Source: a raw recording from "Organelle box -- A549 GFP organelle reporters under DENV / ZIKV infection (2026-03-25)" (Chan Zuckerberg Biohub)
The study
Live A549 human lung adenocarcinoma cells, each well carrying one GFP-tagged organelle marker, were imaged in 3D every 6 h on a spinning-disk confocal, with Dengue virus, with Zika virus, or uninfected (two replicate wells).

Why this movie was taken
It is one field of uninfected control well B1, one of 18 uninfected fields with this marker (wells A1 and B1), for comparison with infected wells C1 (Dengue) and D1 (Zika). It was not chosen for what it shows and may be uneventful. Left: GFP-tagged NPM1, a nucleolus marker, as the archive's maximum projection, which may not span the cells' whole depth; gamma 0.7, and the brightest parts can saturate. Right: label-free phase of the same field, one plane, reconstructed from brightfield. 0.353 µm per pixel. Only 4 frames, at 0, 6, 12 and 18 h after the first; cells can move, divide or detach unseen between them. No virus was added to this well. Bleaching, drift and focus are not corrected. Fields of one well may overlap and are not independent replicates.

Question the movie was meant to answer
Without virus, what do the NPM1 signal and the cells' number, shape and position look like over 18 h, and does anything change?

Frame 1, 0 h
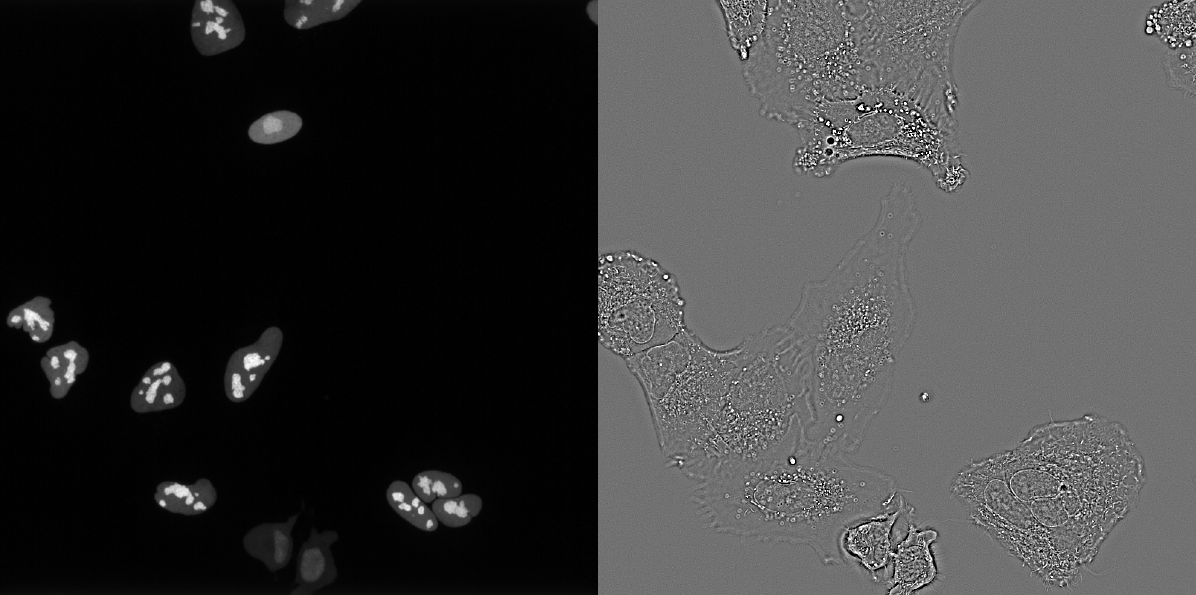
These are A549 lung carcinoma cells, spread thinly and alone or in small islands. NPM1 is an abundant, mobile protein of the nucleolus's outer granular region, where ribosomal subunits are assembled. It exchanges constantly with the nucleoplasm, so its distribution is a readout of nucleolar organisation: in other work, many stresses, including blocked rRNA synthesis, reshape nucleoli and release NPM1 into the nucleoplasm [PMC6551681], and mitosis disperses it. This well received no virus, so it shows how much nucleoli and cells vary over 18 h on their own.

Most of the roughly 14 nuclei look like active interphase nuclei, with NPM1 concentrated in several irregular, lobed nucleoli about four to eight times brighter than the nucleoplasm. One oval nucleus differs: its nucleoplasm is brighter and its single compact nucleolus stands only about twofold above it, although its average NPM1 is like the others'. The protein is therefore shared out differently rather than much more abundant. The nucleus lies in a granular cell with dark vacuoles and a concave free edge, so nucleolar stress is possible, though one frame cannot establish it.

Two small, adjoining cells at the lower edge carry weak NPM1 through the cell body, with more in a reforming nucleus, narrow in one cell and oval in the other. They are probably daughters just out of mitosis, still reimporting NPM1 and rebuilding nucleoli; sick or low-expressing cells are alternatives. Nearby, three nuclei press together with no visible cell border between them; they may share a cell or belong to tightly packed neighbours.

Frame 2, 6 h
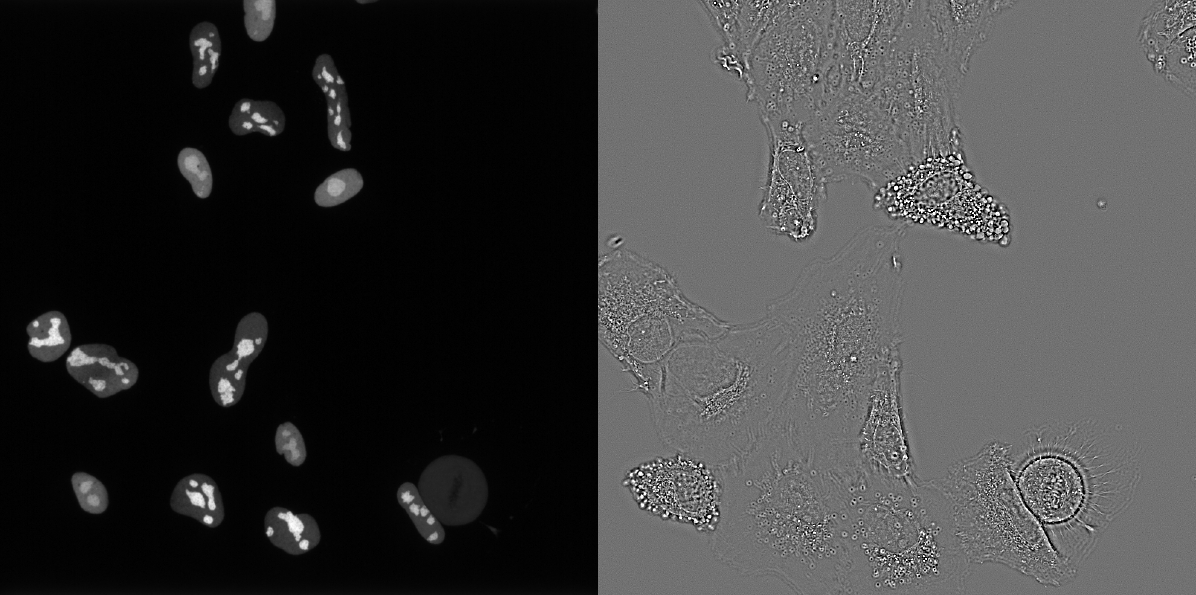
One cell has entered mitosis where two of the three pressed-together nuclei lay: it has rounded up, holding the substrate by radiating retraction fibres, and its NPM1 is dim and diffuse, with a dark central bar about 12 µm long that is probably the metaphase plate excluding it. In other cells, CDK1–cyclin B represses rRNA synthesis in mitosis [PMC4449194], as nucleoli come apart. The third nucleus stays in a flat interphase cell behind a clear border. Because the round cell stands in for both missing nuclei, it may have been binucleate; one of the two leaving is the alternative.

The compact-nucleolus cell has survived and is probably the one now shifted along its island, packed with refractile granules. Four other nuclei, one cut by the field's edge, share its bright nucleoplasm and low-contrast nucleoli, mostly in small, contracted or granular cells, so this uninfected state is not rare. Two of them are small (about 120–135 µm²) and new to the lower island, whose five lobed nuclei all have likely counterparts at 0 h. They are probably the earlier weak pair, separated and with nuclear NPM1 restored, but the gap prevents tracking.

Elsewhere nucleoli stay lobed; one nucleus has pinched into a dumbbell, its main nucleoli keeping their arrangement, and one in the upper island is drawn out into a long rod. Interphase nuclei still number about 14, plus the mitotic cell, so there is no clear net growth yet.

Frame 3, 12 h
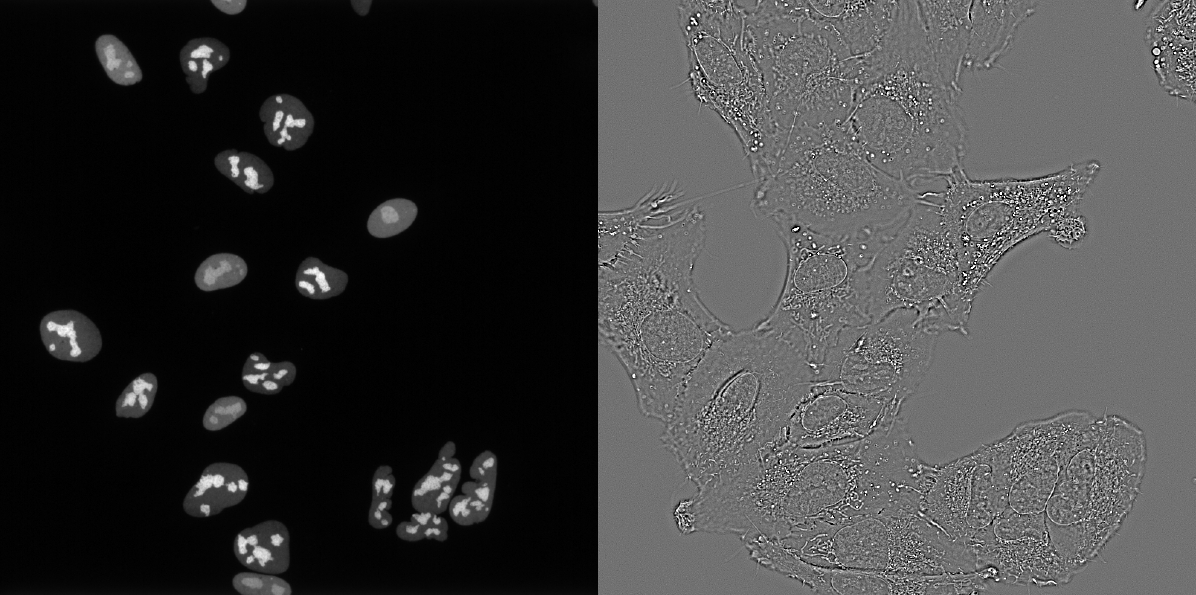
The mitotic cell is gone and has probably finished dividing, its products having rebuilt nucleoli: a spread group with four irregular nuclei, all with bright lobed NPM1, lies where it and its neighbour were. The narrow outer nucleus is probably the old interphase neighbour. That leaves three nuclei where a normal division gives two, and they are unequal, about 220, 165 and 80 µm². This fits a multipolar or faulty division, perhaps of a binucleate cell; in other epithelial cells, binucleates do divide three ways into unequal daughters [PMC5355243]. The single straight plate seen earlier gave no sign of a third pole, and a cell moving in remains possible. Nuclei now number about 20, from division, migration or both.

Cells have spread and moved until the upper and lower islands join broadly, covering about two thirds of the field against roughly half at 6 h. The compact-nucleolus cell, if tracked correctly, is now stretched out with far fewer granules, so that granularity was not terminal. About six nuclei, two of them cut by the field's edge, show bright nucleoplasm and low-contrast nucleoli, several irregular rather than rounded. That argues against uniform rRNA-synthesis arrest and favours a difference between cells. No dumbbell nucleus remains: it may have relaxed, but two smaller lobed nuclei now lie near its place, so its cell may equally have divided in the gap.

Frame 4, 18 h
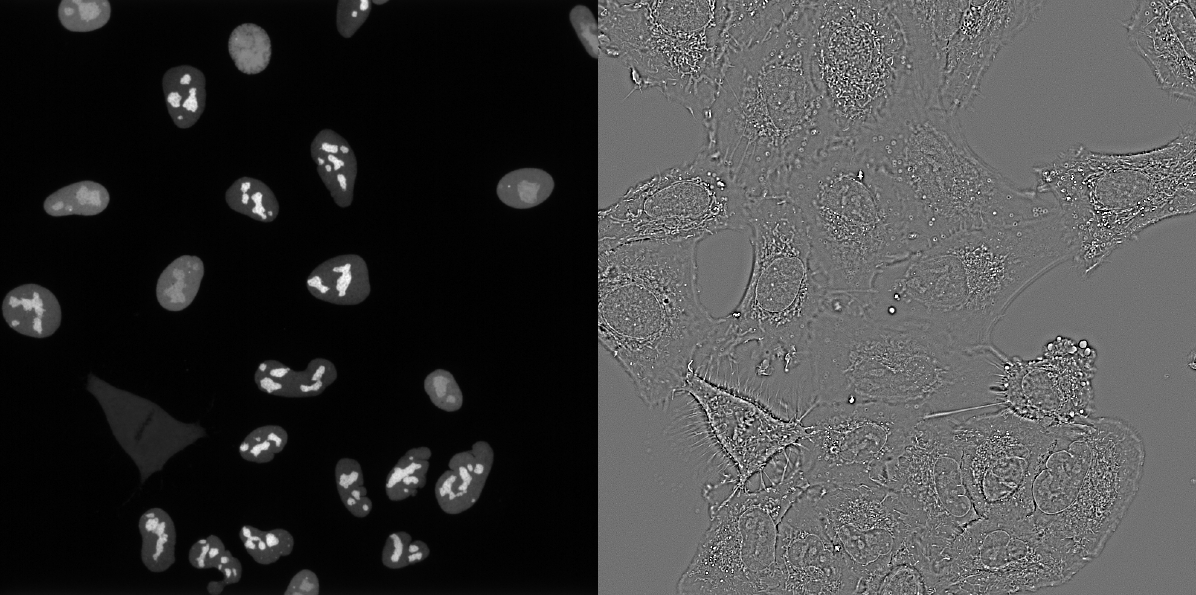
A second cell is now in mitosis. Its NPM1 is dim and fills the whole cell around a central dark bar, probably the metaphase plate, so the nucleoli have come apart. The cell keeps an angular outline pinned by retraction fibres, so it has rounded less than the first. A lobed-nucleolus cell lay there at 12 h, but its nucleus was small for a cell about to divide, so the mother is uncertain. Near the lower edge, two small neighbouring nuclei with lobed nucleoli may be sisters from a division in the gap. Near the top, a round nucleus has bright, speckled NPM1 but no distinct nucleoli, and a ragged outline. It may be in late prophase, dispersing NPM1 inside a still-intact envelope, though an extreme of the low-contrast state is possible.

The four-nucleus group persists with lobed nucleoli and unequal nuclei, and borders now show between several of them, so they look like separate cells; the extra nucleus stays unexplained. One notched nucleus has bent into two lobes, each keeping nucleoli, so strong nuclear deformation recurs here without virus. Seven nuclei besides the speckled one are low-contrast. One keeps its irregular nucleolus and place, and the compact-nucleolus cell is probably the one at the sheet's free edge, its single faint nucleolus unchanged, supporting a stable cell-to-cell difference. Another such nucleus sits in a contracted, blebbing cell, possibly stressed. Nuclei number about 23 plus the mitotic cell, and cells cover about three quarters of the field: the culture is still proliferating, with migration contributing.

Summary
NPM1 is a mobile protein that concentrates in nucleoli where ribosomal subunits are assembled and disperses when nucleoli come apart in mitosis. At 0 h, about 14 nuclei lay in sparse A549 cells and small islands. Most held lobed, high-contrast nucleoli; one had a bright nucleoplasm and a compact, faint nucleolus, and two small cells, probably new daughters, carried weak NPM1 through the cell body.

By 6 h, one cell had rounded into mitosis, with dim NPM1 spread through it around a probable metaphase plate. By 12 h that cell was gone, and four nuclei with rebuilt, bright nucleoli lay where it and its neighbour had been. The cells had also spread, broadly joining the two islands.

At 18 h, a more angular cell was in mitosis, a speckled nucleus may have been in late prophase, and about 23 interphase nuclei were present. Lobed nucleoli stayed the commonest form throughout, beside a distinct minority of low-contrast nuclei. Nuclei repeatedly bent or pinched.

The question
The movie answers this partly. Without virus, most nuclei keep bright, lobed nucleoli in all four frames, roughly four to nine times above the nucleoplasm, and their average NPM1 stays level within a few per cent. NPM1 spreads through the cell in mitosis (6 and 18 h). Interphase nuclei number about 14, 14, 20 and 23, with one mitotic cell besides at 6 and 18 h; division contributes, but migration across the edges prevents a growth rate. Cells spread, move and form a more continuous sheet, their cover rising from under half to about three quarters of the field. Granular cells are conspicuous at 0 and 6 h, less so later, and one cell is contracted and blebbing at 18 h. So an uninfected field does change. Six-hour gaps make cell identities uncertain. Almost no NPM1 signal is saturated, but a projection cannot give total NPM1 in rounded cells, and one field can neither define the normal range nor show a virus effect.

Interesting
1. Low-contrast nuclei went from one clear case at 0 h to five, six and about seven later, roughly a third of nuclei. Their nucleolus stands only about twofold above the nucleoplasm, with average nuclear NPM1 unchanged, so the protein is distributed differently. They tend to sit in contracted or granular cells. Another field of this well had four or five per frame, two fields of the other control well none or one, and one Dengue and one Zika field four to eight, so the state does not need virus and may vary between wells. Altered rRNA synthesis, stress or a cell-cycle stage could cause it. The bright nucleoli rebuilt in the group at 12 h argue against a simple post-mitotic delay, and one cell probably kept the state for 18 h. Confidence is high for the pattern, low for the cause. Test: frequent imaging with a cell-cycle reporter, then nascent-rRNA labelling.

2. Two of three pressed nuclei gave way to one mitotic cell at 6 h, and beside the old neighbour three unequal nuclei lay there at 12 h, giving four in all, still four at 18 h. A multipolar or faulty division of a binucleate cell is possible; an incoming cell is also plausible, and the single straight plate gave no sign of a third pole. Confidence is low. Test: imaging every few minutes with chromatin, spindle and membrane markers.

3. Dumbbell, rod-shaped and strongly bent nuclei appear, most clearly at 6 and 18 h, while keeping bright nucleoli. Crowding or cytoskeletal force may deform them. Whether they recover is unknown, since the dumbbell cell may have divided unseen. Confidence is high for the shapes, low for the cause. Test: lamin and actin imaging with myosin inhibition.

